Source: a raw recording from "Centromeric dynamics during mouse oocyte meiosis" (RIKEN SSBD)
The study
The collection holds confocal time-lapses of mouse oocytes in meiosis, on SUMO, the PIAS ligases (a family of SUMO ligases), Sgo2 and PP2A at centromeres, and on centromeric cohesion.

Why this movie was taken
It is one recording of a set in which oocytes express PIAS1, PIAS2, PIAS3 or PIAS4 fused to mEGFP, apparently to compare where each is found. Three listed recordings are of PIAS3; this is one. No drug or other treatment is stated. Left panel: fluorescence, a maximum projection of 17 planes 1.5 µm apart, so depth is lost. Green is mEGFP-PIAS3; magenta is not named and is probably H2B-mCherry (chromosomes). Right panel: transmitted light, middle plane only. 0.166 µm per pixel, field 43 µm; 220 frames about 3.03 min apart, 0 to 663.3 min, with no clock printed. The meiotic stage at the first frame is not recorded. Whole-field jumps are probably the microscope re-centring on the chromosomes. Images are smoothed, gamma 0.8, with one fixed contrast per channel, so a weak channel can show mostly background; bleaching is uncorrected. The recording was not chosen for what it shows and may be uneventful.

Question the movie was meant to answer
Where is mEGFP-PIAS3 in the oocyte relative to the chromosomes, and does its location or brightness change over the recording?

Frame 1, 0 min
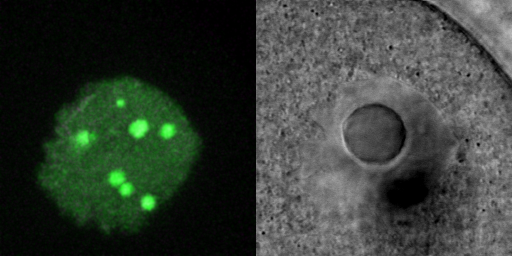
The oocyte is still in prophase I, with its large nucleus, the germinal vesicle, intact. mEGFP-PIAS3 fills this nucleus, about 28 µm across, and is nearly absent from the cytoplasm, so the envelope still separates the two compartments. Transmitted light agrees, showing granule-free nucleoplasm around a sharp, spherical nucleolus about 10 µm wide.

Mouse oocytes are known to arrest here until falling cAMP lets CDK1 become active. The nucleolus and envelope then break down, chromosomes condense, and a spindle assembles, separates homologues and expels a polar body. PIAS proteins help attach SUMO to target proteins, and SUMOylation has been linked to chromosome and centromere function. The recording asks where PIAS3 goes if the oocyte takes this route.

At present PIAS3 is diffuse in the nucleoplasm and concentrated in about seven rounded foci, roughly 1.5–3 µm wide. Presumed H2B is weak but already raised over them, about 2.5–4.5 times the nucleoplasm. That favours compact chromatin such as pericentromeric heterochromatin, where SUMO gathers in immature mouse oocytes (PMC9194678), although leakage of the very bright PIAS3 signal could mimic it. PML bodies are less likely, since mouse oocytes are reported to lack them (PMC9194678); bodies induced by overexpression remain possible. The projection hides whether any focus touches the nucleolus. The scalloped nuclear edge may be envelope folding, which can precede breakdown but also occurs during arrest (PMC9424315), or the nucleus moving during scanning.

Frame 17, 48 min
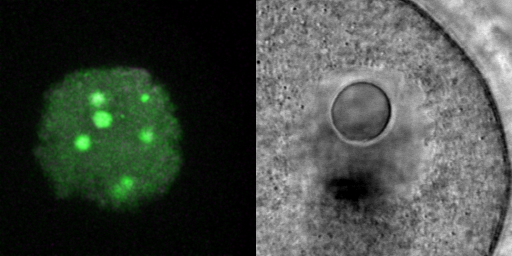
The oocyte remains in prophase I for these 48 minutes. mEGFP-PIAS3 still stops sharply at the edge of the germinal vesicle, so the envelope is holding, and the round, roughly 10 µm nucleolus is intact. The scalloped nuclear outline changes from one moment to the next without progressing, so it gives no clear sign that breakdown is near.

PIAS3 stays in about the same seven foci and the diffuse nucleoplasmic pool, with no lasting brightness change. The foci move relative to each other by several micrometres: close neighbours separate by 15 min, and the arrangement shifts again between 39 and 48 min, as the oocyte's edge also changes position. A dark, out-of-focus cytoplasmic body overlying the nucleus in projection, probably an injected oil droplet, also swings about 8 µm relative to the nucleolus. The nucleus or whole oocyte therefore probably rolled; in other mouse oocytes, cytoplasmic forces also agitate the nucleus and its contents (PMC9424315). No fusion is evident, and apparent contacts may be overlaps in depth.

Most foci carry some presumed H2B, in proportions to PIAS3 that differ several-fold, which signal leakage alone explains poorly. Chromatin-attached sites are therefore favoured, though free nuclear bodies remain possible.

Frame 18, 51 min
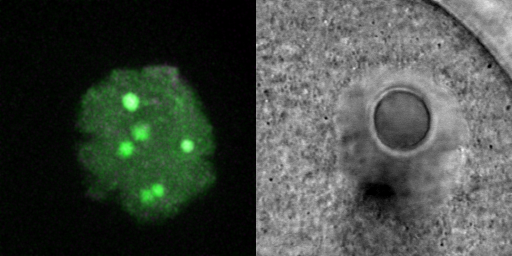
The oocyte is still arrested in prophase I. mEGFP-PIAS3 still stops at the nuclear edge, and the nucleolus remains round and sharply bounded, so the envelope shows no sign of opening. The nucleus, nucleolus and oocyte margin all shift together by about 6–7 µm, which is re-centring or drift of the whole cell rather than nuclear migration.

Six PIAS3 foci are now clear instead of seven. Most keep roughly their former arrangement, but the small one near the upper nuclear edge is no longer distinct. Two blurred foci have become sharp and bright while a large bright one has dimmed. These opposite changes, with a slightly smaller nucleolar cross-section, suggest a change in depth rather than PIAS3 moving between bodies. The imaged stack, about 24 µm deep, is shallower than the nucleus, so the missing focus has probably left it; dispersal cannot be excluded. The lowest two foci lie side by side but remain separate, so no fusion is seen.

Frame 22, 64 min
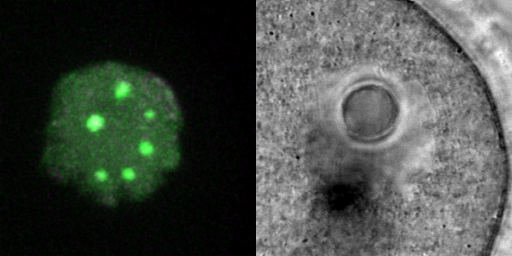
The oocyte stays in prophase I: mEGFP-PIAS3 remains confined to the nucleus, the nucleolus is round and sharp, and the diffuse PIAS3 pool is steady.

The PIAS3 bodies remain mobile. Top and right-hand foci shift clockwise around the nucleus, while the lowest pair separates from about 2 to 4.5 µm. The nucleolus barely moves relative to the nuclear outline, so rigid rotation in the image plane is not enough; tilting or local stirring probably contributes. A small focus reappears near the upper right nuclear edge at 55 min, fades at 61 and returns by 64, which favours movement in depth over dispersal.

The two central foci touch at 55 min and cannot be resolved at 58; the signal is elongated at 61 and rounder, about 3 µm wide, at 64. This could be the first fusion, as liquid-like bodies would do, but one body passing over the other fits equally well. Renewed separation would rule out fusion.

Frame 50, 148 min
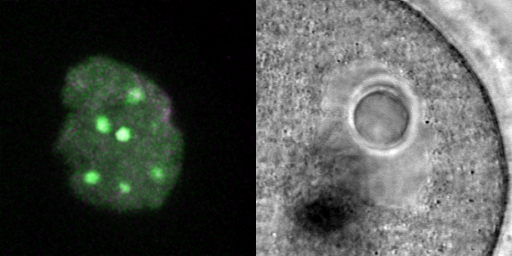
The oocyte is still in prophase I at 148 min: PIAS3 remains enclosed by the nuclear envelope and the nucleolus is still round and sharp. The nucleus itself is less regular, changing from nearly round to about 21 by 26 µm with indented sides. Cytoplasmic forces on a pliable envelope, tilting, or early envelope folding could explain this. The dark cytoplasmic body, probably an oil droplet, moves out from beneath the nucleus, from about 14 to 18 µm from the nucleolar centre, so it might also press on the nuclear side.

The possible fusion is now ruled out. The two central PIAS3 bodies are distinct again by 67 min, overlap repeatedly, as at 82 and 121 min, and lie almost 4 µm apart by 148, so they passed over each other or touched without merging. All seven bodies probably persist, though the small one at the nuclear edge has nearly faded again.

These two bodies and the top one stay within or beside the nucleolar outline as the nucleolus shifts. They may be attached to its surface, perhaps through perinucleolar chromatin, although projection cannot establish contact. Presumed H2B in the nucleoplasm rises by about a third while diffuse PIAS3 barely changes, so H2B-mCherry accumulation explains the shift better than mEGFP bleaching.

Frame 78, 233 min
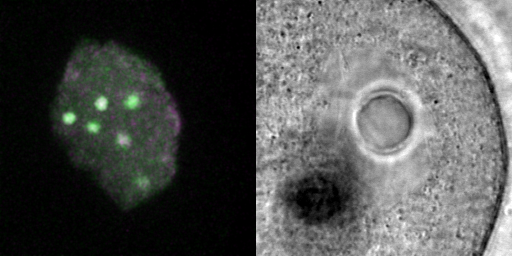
The oocyte is still in prophase I at 233 min. The nucleolus remains round, and mEGFP-PIAS3 has not spread into the cytoplasm, so the envelope still separates the compartments. Four other oocytes of this set, filmed the same day with PIAS2, PIAS3 or PIAS4, emptied their nuclei of the fusion protein by about 60 min. An inhibitor is therefore unlikely, and this cell has probably failed to resume meiosis. The nucleus is now about 21 by 29 µm. Its indentations come and go, with a deep notch at 218 min gone by 233, which fits a pliable envelope better than progressive disassembly.

The bodies keep rearranging within 12–15 min. Close pairs separate again, so there is still no convincing fusion; six remain visible.

The diffuse PIAS3 pool has dimmed by about a fifth since 148 min, probably through bleaching, though protein turnover is possible. Several bodies now show relatively more presumed H2B, including one with weak PIAS3, which simple bleed-through explains poorly. This strengthens the alternative that some bodies mark compact chromatin such as pericentromeric chromocentres. No H2B ring surrounds the nucleolus, tentatively suggesting the non-surrounded-nucleolus state, in which fewer oocytes complete maturation (45% versus 82%, PMC4016838).

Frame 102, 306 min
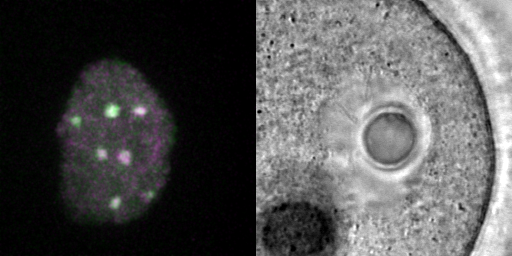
The oocyte is still arrested in prophase I at 306 min: mEGFP-PIAS3 remains inside the nucleus and the nucleolus is round and sharply bounded. The envelope formed a deep notch near the nucleolus from 245 to 270 min, but its outline is smoother again by 282, more evidence of reversible bending than of progressive breakdown. Meanwhile the dark cytoplasmic body comes into focus as a speckled oval and moves from about 16 to 21 µm from the nucleolar centre.

Seven PIAS3 bodies are visible again, so the one missing at 233 min had probably left the imaged depth. Two touching bodies at 294 min lie about 3.5 µm apart by 306, so there is still no fusion.

Two bodies have stayed on opposite sides of the nucleolus, within or near its outline, as it shifted, while others rearranged. That strengthens the case for attachment to its surface. Both now carry relatively strong presumed H2B, as perinucleolar heterochromatin would, whereas a neighbouring body stays PIAS3-rich. The bodies may therefore differ in kind or chromatin content, although depth and bleaching also affect these ratios. A complete H2B ring remains absent.

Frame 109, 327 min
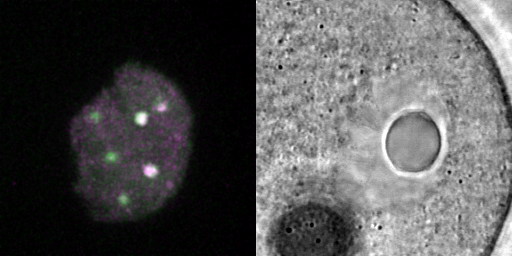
The oocyte remains in prophase I at 327 min: the envelope still confines mEGFP-PIAS3, and the nucleolus stays round and sharp. A shallow dent in the envelope on the side away from the nearest cell margin deepens into a notch between 315 and 321 min and persists. Earlier notches reversed and no PIAS3 leaks here, so a local push by the cytoplasm is more likely than the start of breakdown.

As the notch deepens, the two central bodies separate from about 4.5 to 7 µm and the nucleolar cross-section becomes slightly larger. The nucleus probably tilted or shifted in depth as it deformed. One of those bodies stays at the nucleolar edge while the other moves clear, again consistent with only some bodies being attached there.

The neighbouring body I called persistently PIAS3-rich alternates between PIAS3-rich and mixed signal within minutes, so momentary PIAS3-to-H2B ratios cannot classify bodies; noise or movement between channel scans could explain this.

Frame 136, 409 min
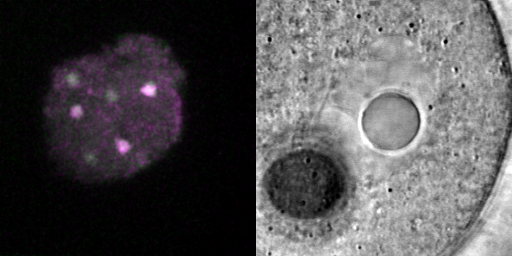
The oocyte is still arrested in prophase I at 409 min, because mEGFP-PIAS3 stays inside the nucleus and the nucleolus is intact. The envelope continues to bend reversibly: the notch smooths by 354 min, re-forms by 382 and is shallow again by 394. The nucleus ends rounder, about 24 by 25 µm, and thin curved lines beside the nucleolus are probably envelope folds or its edge in that plane. The nucleolus lies roughly 3 µm farther from the cell margin, so it and the nucleus probably shifted together.

Six PIAS3 bodies remain distinct, without fusion. One stays at the nucleolar outline throughout, and one or two others stay close to its opposite side, further supporting perinucleolar attachment.

PIAS3 was still bright in several bodies at 339 min but is weaker by 409, when presumed H2B dominates the three brightest. No matching PIAS3 gain appears in the nucleoplasm or cytoplasm, so bleaching or turnover is likelier than relocation. H2B enrichment in these bodies favours compact chromatin, although an H2B ring around the nucleolus is still absent.

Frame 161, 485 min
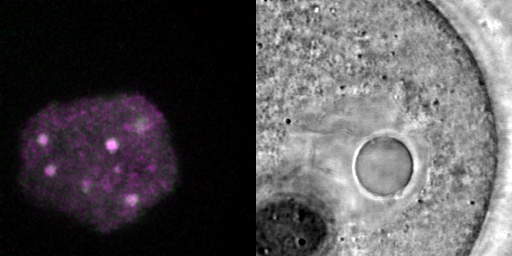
The oocyte remains in prophase I at 485 min: mEGFP-PIAS3 is still absent from the cytoplasm, and the nucleolus keeps its round, roughly 10 µm profile. A small refractile spot shows inside it from about 472 min and lies near its rim by 485, perhaps a cavity. The envelope still bends reversibly. The notch facing the cell interior smooths by 433 min, and a small one on the opposite side from the nucleolus appears at 460 and is gone by 472. The nucleus ends angular, about 24 by 27 µm. Its straight lower side faces a dark, oval cytoplasmic inclusion, probably oil from microinjection, which might press on it.

Six PIAS3 bodies persist, with a tiny extra spot over the nucleolus. Two remain within about 1 µm of the nucleolar outline, on roughly opposite sides, as the whole cell shifts, again supporting attachment. A third sits farther out, alternately blurred and sharp, as movement in depth would produce. It comes within about 4 µm of a neighbour at 472 min, then separates.

PIAS3 is now faint in both nucleoplasm and bodies, with no gain elsewhere, so bleaching or turnover remains likelier than relocation.

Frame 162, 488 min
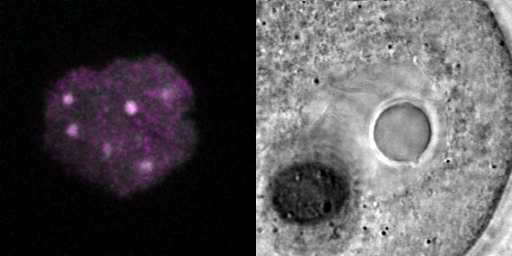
The oocyte is still in prophase I. mEGFP-PIAS3 stays inside the nucleus and the nucleolus is round and sharp. The nucleus, granules and dark inclusion all shift together by about 7 µm, so this is re-centring or drift of the whole cell.

Within that shift, the envelope bends again in 3 min. Shallow dents appear on the nucleus's upper side and beside the nucleolus, and the fold-like lines in the nucleoplasm rearrange. PIAS3 does not leak out, so this is probably more of the earlier cytoplasmic pushing.

The same six PIAS3 bodies persist, moving about 1–2 µm at most relative to the cell; the tiny extra spot is no longer distinct. The nucleolus lags by about 1 µm, yet two bodies stay at its outline, again favouring attachment.

The inclusion, whole again in the field, is oval, about 10 by 13 µm, and appears to enclose small droplets. Other oocytes of this set contain droplets of similar size, and one looks just as dark and speckled in some focal planes, so injection oil remains the best explanation. It still abuts the straight nuclear side, so it could be pressing there.

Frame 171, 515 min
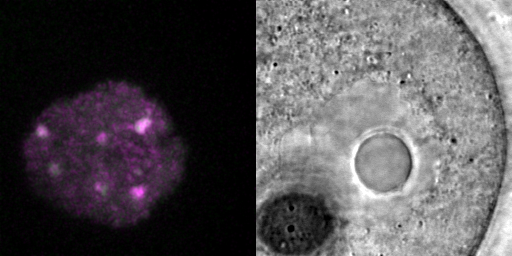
The oocyte is still in prophase I at 515 min. mEGFP-PIAS3, now faint, shows no spread into the cytoplasm, and the nucleolus remains round and sharply bounded. The shallow dent on the nucleus's upper side smooths out by about 503 min, while a small one beside the nucleolus persists. The fold-like lines rearrange within minutes and become less distinct, again fitting a flexible envelope rather than breakdown.

Six bodies persist without fusion. Relative to the nucleolus they move about 1–2.5 µm in different directions, so whole-cell drift is not the only motion. The upper body nearest the cell margin sharpens and brightens by 497 min, whereas the central one dims from about 503. Tilting in depth explains these opposite changes better than exchange of PIAS3.

That central body was at the nucleolar outline at 488 min but now lies over 1 µm outside it, which weakens my case for its attachment. The lowest body remains within about 1 µm. The cytoplasmic inclusion still abuts the nucleus; droplets within it appear and disappear, through internal movement or focus.

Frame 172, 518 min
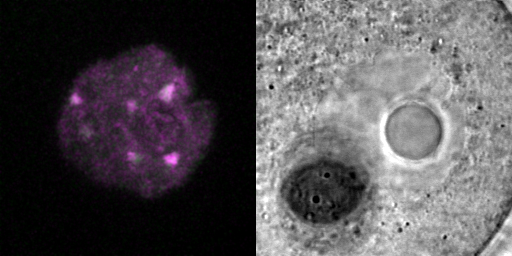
The oocyte is still arrested in prophase I: faint mEGFP-PIAS3 shows no spread into the cytoplasm, and the nucleolus remains round and sharp. Nucleolus, PIAS3 bodies and cytoplasmic inclusion all shift together by about 7–8 µm, so this is another re-centring or drift of the whole cell.

Beyond that shift, the small dent in the envelope beside the nucleolus deepens into a clear notch within 3 min. The PIAS3 body next to it moves about 1 µm inward relative to the nucleolus, as expected if the cytoplasm pushed the envelope in, although tilting could do the same. Earlier notches reversed, so this alone does not signal breakdown.

All six bodies persist. The lowest stays at the nucleolar outline and the central one remains over 1 µm outside it, so the evidence for attachment is unchanged. Two droplets inside the inclusion, if the same ones, shift by about 2 µm relative to each other, suggesting a fluid interior, though rotation could contribute.

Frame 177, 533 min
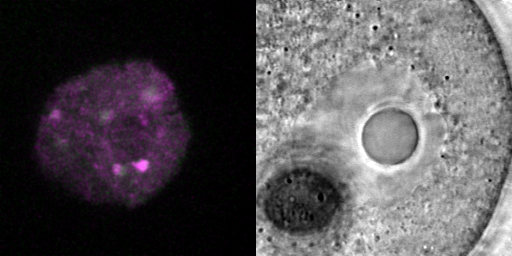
The oocyte remains in prophase I at 533 min: mEGFP-PIAS3, still faint, does not appear in the cytoplasm, and the nucleolus stays round and sharp. The notch beside the nucleolus is shallow by 524 min, partly re-forms around 530 and is shallow again by 533. Cytoplasmic pushing on a pliable envelope therefore remains the best explanation, rather than the start of breakdown.

Six bodies persist. The lowest pair closes from about 6 to 4 µm, mostly between 527 and 530 min, without touching. Its two members move in opposite directions around the nucleolus, which rigid rotation within the image plane cannot explain. One shifts about 1 µm yet stays at the nucleolar outline, as a perinucleolar body sliding along the surface or carried by tilting would.

The central body brightens at 521–524 min and then blurs, and the upper one also becomes diffuse, probably through depth changes. With no PIAS3 gain elsewhere, there is no sign of relocation. Droplets inside the cytoplasmic inclusion keep rearranging, supporting a fluid interior.

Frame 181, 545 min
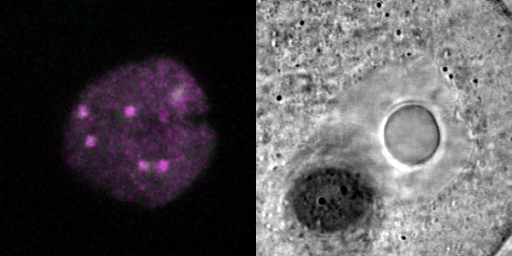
The oocyte remains in prophase I at 545 min: faint mEGFP-PIAS3 shows no cytoplasmic spread and the nucleolus is intact. The envelope notch beside the nucleolus re-forms by 539 min and is sharp and about 3–4 µm deep by 545. The adjacent upper PIAS3 body moves about 1 µm away from the nucleolus rather than inward, which weakens my earlier suggestion that the notch pushes it. Nucleus, inclusion and cell margin also shift together by nearly 4 µm, mostly after 542 min.

Six bodies persist. The lowest pair closes further, from about 4 to 3.3 µm, without touching, and stays near the nucleolar outline. The central body sharpens at 536 min, fades, then returns at 545, while the lower body at the nuclear side farthest from the cell margin brightens by 542. Changes this quick probably reflect depth rather than PIAS3 exchange. Presumed H2B dominates most bodies, but the diffuse upper one keeps relatively more PIAS3 in every frame, so differences between bodies remain possible.

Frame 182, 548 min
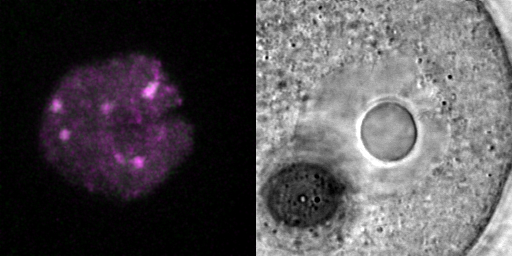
The oocyte stays in prophase I: faint mEGFP-PIAS3 still shows no spread into the cytoplasm, and the nucleolus remains round and sharp. Nucleus, nucleolus, inclusion and cell margin shift together by about 4 µm, again re-centring or whole-cell drift.

Within that shift, the envelope notch beside the nucleolus deepens slightly and the nuclear edge above it becomes ragged. A local cytoplasmic push remains likelier than breakdown, since nothing leaks out.

The upper body, diffuse at 545 min, is now the brightest, sharp and elongated to about 3 µm, while the central body and one of the lowest pair dim. With a changed view of the inclusion's droplets, this favours tilt or a depth change over PIAS3 exchange. The elongation could be two overlapping bodies or movement during scanning. Presumed H2B now dominates the upper body too, which weakens my suggestion that it is distinctly PIAS3-rich. The lowest pair stays about 3.3 µm apart, without fusion.

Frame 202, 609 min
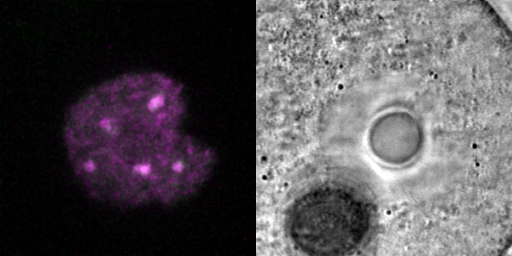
The oocyte is still in prophase I at 609 min: faint mEGFP-PIAS3 remains within the nucleus and the nucleolus stays round and sharp. The envelope notch beside the nucleolus has widened from a narrow slit into a cleft roughly 10 µm across and 4–5 µm deep. Most of this happens by 578 min and it persists, so it is the longest-lasting indentation so far. With no leakage, sustained cytoplasmic pushing or folding is likelier than breakdown.

The nucleus probably also tilts or shifts in depth. The nucleolar cross-section shrinks slightly, and the inclusion moves several micrometres relative to the nucleolus. Most PIAS3 bodies fade until three dominate at 578–588 min, but five are clear by 600. One, relatively PIAS3-rich, lies 4 µm from the lowest body, then 6 µm by 609. I can no longer match every body to its predecessor. The lowest stays within about 1 µm of the nucleolus, still consistent with attachment.

Small refractile spots show in the nucleolus from about 554 to 588 min, as one did at 472, and are gone by 609. The nucleoli of two sister oocytes contain similar round spots, so nucleolar cavities moving through focus are likely, though out-of-plane structures are possible.

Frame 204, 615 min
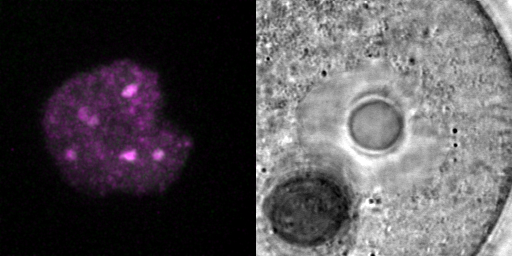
The oocyte is still in prophase I at 615 min: faint mEGFP-PIAS3 shows no spread into the cytoplasm, and the nucleolus remains round and sharp. Nucleus, nucleolus, inclusion and cell margin shift together by about 4 µm, so this is whole-cell drift or re-centring. The wide envelope cleft keeps its shape, as a sustained indentation rather than brief pushing would.

Relative to the nucleolus, the lowest and upper bodies each slide about 1 µm around it in the same rotational sense, while the two outer lower bodies hardly move. The nucleolus may have turned slightly, carrying bodies attached to its surface, or the chromatin around it moved locally. This modestly supports attachment for the lowest body, which stays within 1 µm of the outline; the upper lies farther out. The lowest thereby closes from 6 to 5 µm on its neighbour.

The central body now shows two lobes almost 2 µm apart, perhaps two bodies that had overlapped in depth. That could account for the missing sixth.

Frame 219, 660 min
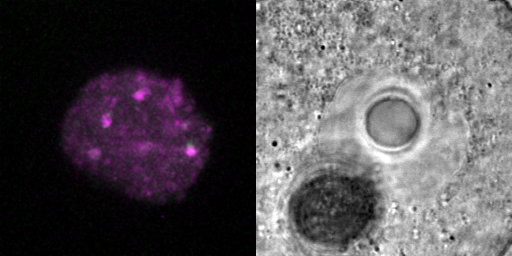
The oocyte is still in prophase I at 660 min: faint mEGFP-PIAS3 shows no spread into the cytoplasm and the nucleolus remains round and sharp. The wide envelope cleft opens out mostly between 624 and 636 min, and by 654 that side bulges outward, slightly ragged. Even the longest indentation was therefore reversible, which fits a pliable envelope and weighs against early breakdown. The side facing the inclusion straightens by 636 min, again consistent with pressing there.

The two lobes of the central body separate to about 4 µm by 630 min, confirming two bodies and accounting for the sixth. Only one is clear from 636, so the other has probably overlapped it or left the imaged depth.

The lowest body stays near the nucleolar outline, though blurred by 660. Its outer neighbour moves about 2 µm farther from the nucleolus as the cleft fills out, so their spacing grows unevenly from 5 to nearly 8 µm. That neighbour still carries visible PIAS3 beside presumed H2B, so some PIAS3 persists in bodies after 11 h without relocating.

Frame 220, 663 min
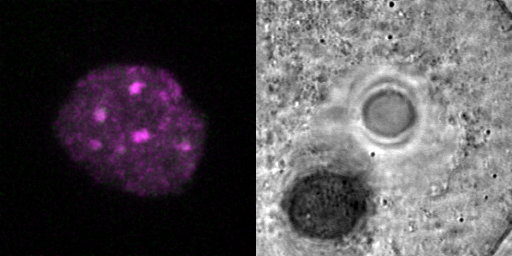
The oocyte ends the recording still arrested in prophase I: the nucleolus is round, and the nucleus remains a coherent, smooth-edged compartment with no PIAS3 detectable in the cytoplasm. PIAS3 is now so faint that slight leakage could be missed, so the intact nucleolus and confined presumed H2B are the stronger evidence against breakdown.

Nucleus, nucleolus and inclusion shift together by about 1.5 µm. The lowest body, blurred at 660 min, becomes sharp and bright at the nucleolar outline, while its outer neighbour dims. The transmitted-light view of the nucleolar rim, envelope and inclusion also changes, so a depth change is likelier than material moving between bodies. The lowest body's reappearance there further supports perinucleolar attachment.

Over 11 h, mEGFP-PIAS3 stays nuclear, diffuse and in six or seven mobile bodies, probably partly heterochromatin, and fades without visible relocation. Meiosis never resumes, so its behaviour on condensed chromosomes or centromeres remains untested here.

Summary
A prophase I mouse oocyte keeps its chromatin and nucleolus inside a large nucleus, the germinal vesicle, until CDK1 activation triggers breakdown. This oocyte stayed arrested for all 663 min, with the envelope confining mEGFP-PIAS3 and the nucleolus remaining round. Four other oocytes of the same set broke down within about an hour, so this one probably failed to resume rather than being held by an inhibitor.

At 0 min PIAS3 filled the nucleoplasm and concentrated in about seven bodies. Six or seven were usually visible afterward, moving by micrometres but never clearly fusing; two that overlapped at 58–64 min were separate by 67. One or two stayed near the nucleolar outline for long periods, though projection cannot prove contact.

Diffuse PIAS3 had fallen by about a fifth at 233 min and to about a third of its start by 663, with no gain elsewhere, so bleaching or turnover is likely. Nucleoplasmic presumed H2B rose about twofold, mostly before 340 min, probably as H2B-mCherry accumulated. The envelope indented repeatedly; even the wide cleft of about 578–624 min opened out by 654. Whole-cell shifts, such as those at 51 and 488 min, were drift or re-centring.

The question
The movie answers the question partly. In prophase I, mEGFP-PIAS3 is nuclear, diffuse and enriched in discrete bodies, most clearly at 0 min. Presumed H2B coincides with the bright bodies from the first hour to the end, and the brightest H2B spots hold about four times the nucleoplasmic level throughout. Its persistence as PIAS3 fades argues against mere signal leakage, and suggests compact chromatin, probably chromocentres. Projection, the unnamed second channel and bodies I could not follow keep this short of proof.

PIAS3 brightness falls strongly from 0 to 663 min without visible relocation, in bodies and nucleoplasm alike, although uncorrected bleaching prevents reading this as protein loss. Meiosis never resumes here, so PIAS3's location on condensed chromosomes, centromeres or spindles is not answered by this cell. In one sister recording that did divide, PIAS3 appeared as spots on the oocyte's chromosomes after the first division.

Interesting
1. PIAS3 bodies near the nucleolus may be perinucleolar heterochromatin. At 663 min two bodies lie on opposite sides of its outline. Confidence is moderate to low: one candidate moved away by 515 min. In immature mouse oocytes SUMO gathers on pericentromeric heterochromatin and PML bodies are reported absent (PMC9194678), which fits chromocentres. Unprojected stacks with DNA, CENP-A, H3K9me3 and PML staining would test this, and lower expression would test for overexpression artefacts.

2. The envelope bends deeply and recovers without PIAS3 leaking visibly, suggesting a pliable nucleus pushed by the cytoplasm, as forces of cytoplasmic motors do in other mouse oocytes (PMC9424315). I am confident of the reversibility, less so of the cause, since tilting and pressure from the neighbouring droplet, probably injected oil, may contribute. Lamin imaging with actin or microtubule inhibitors would test it.

3. No H2B ring surrounds the nucleolus, whereas a sister PIAS3 oocyte that resumed meiosis shows one. An immature, non-surrounded nucleolus could explain the failure to resume, but such oocytes can also break down (PMC4016838), and injection damage is an alternative. DNA staining before imaging, followed by scoring of breakdown, would test it.

4. PIAS3 fades while presumed H2B rises, which could mean PIAS3 turns over faster or simply bleaches. Confidence in either is low. Imaging sibling oocytes only at the start and end, with and without a proteasome inhibitor, would separate these. FRAP would show whether bodies exchange PIAS3 with the nucleoplasm.

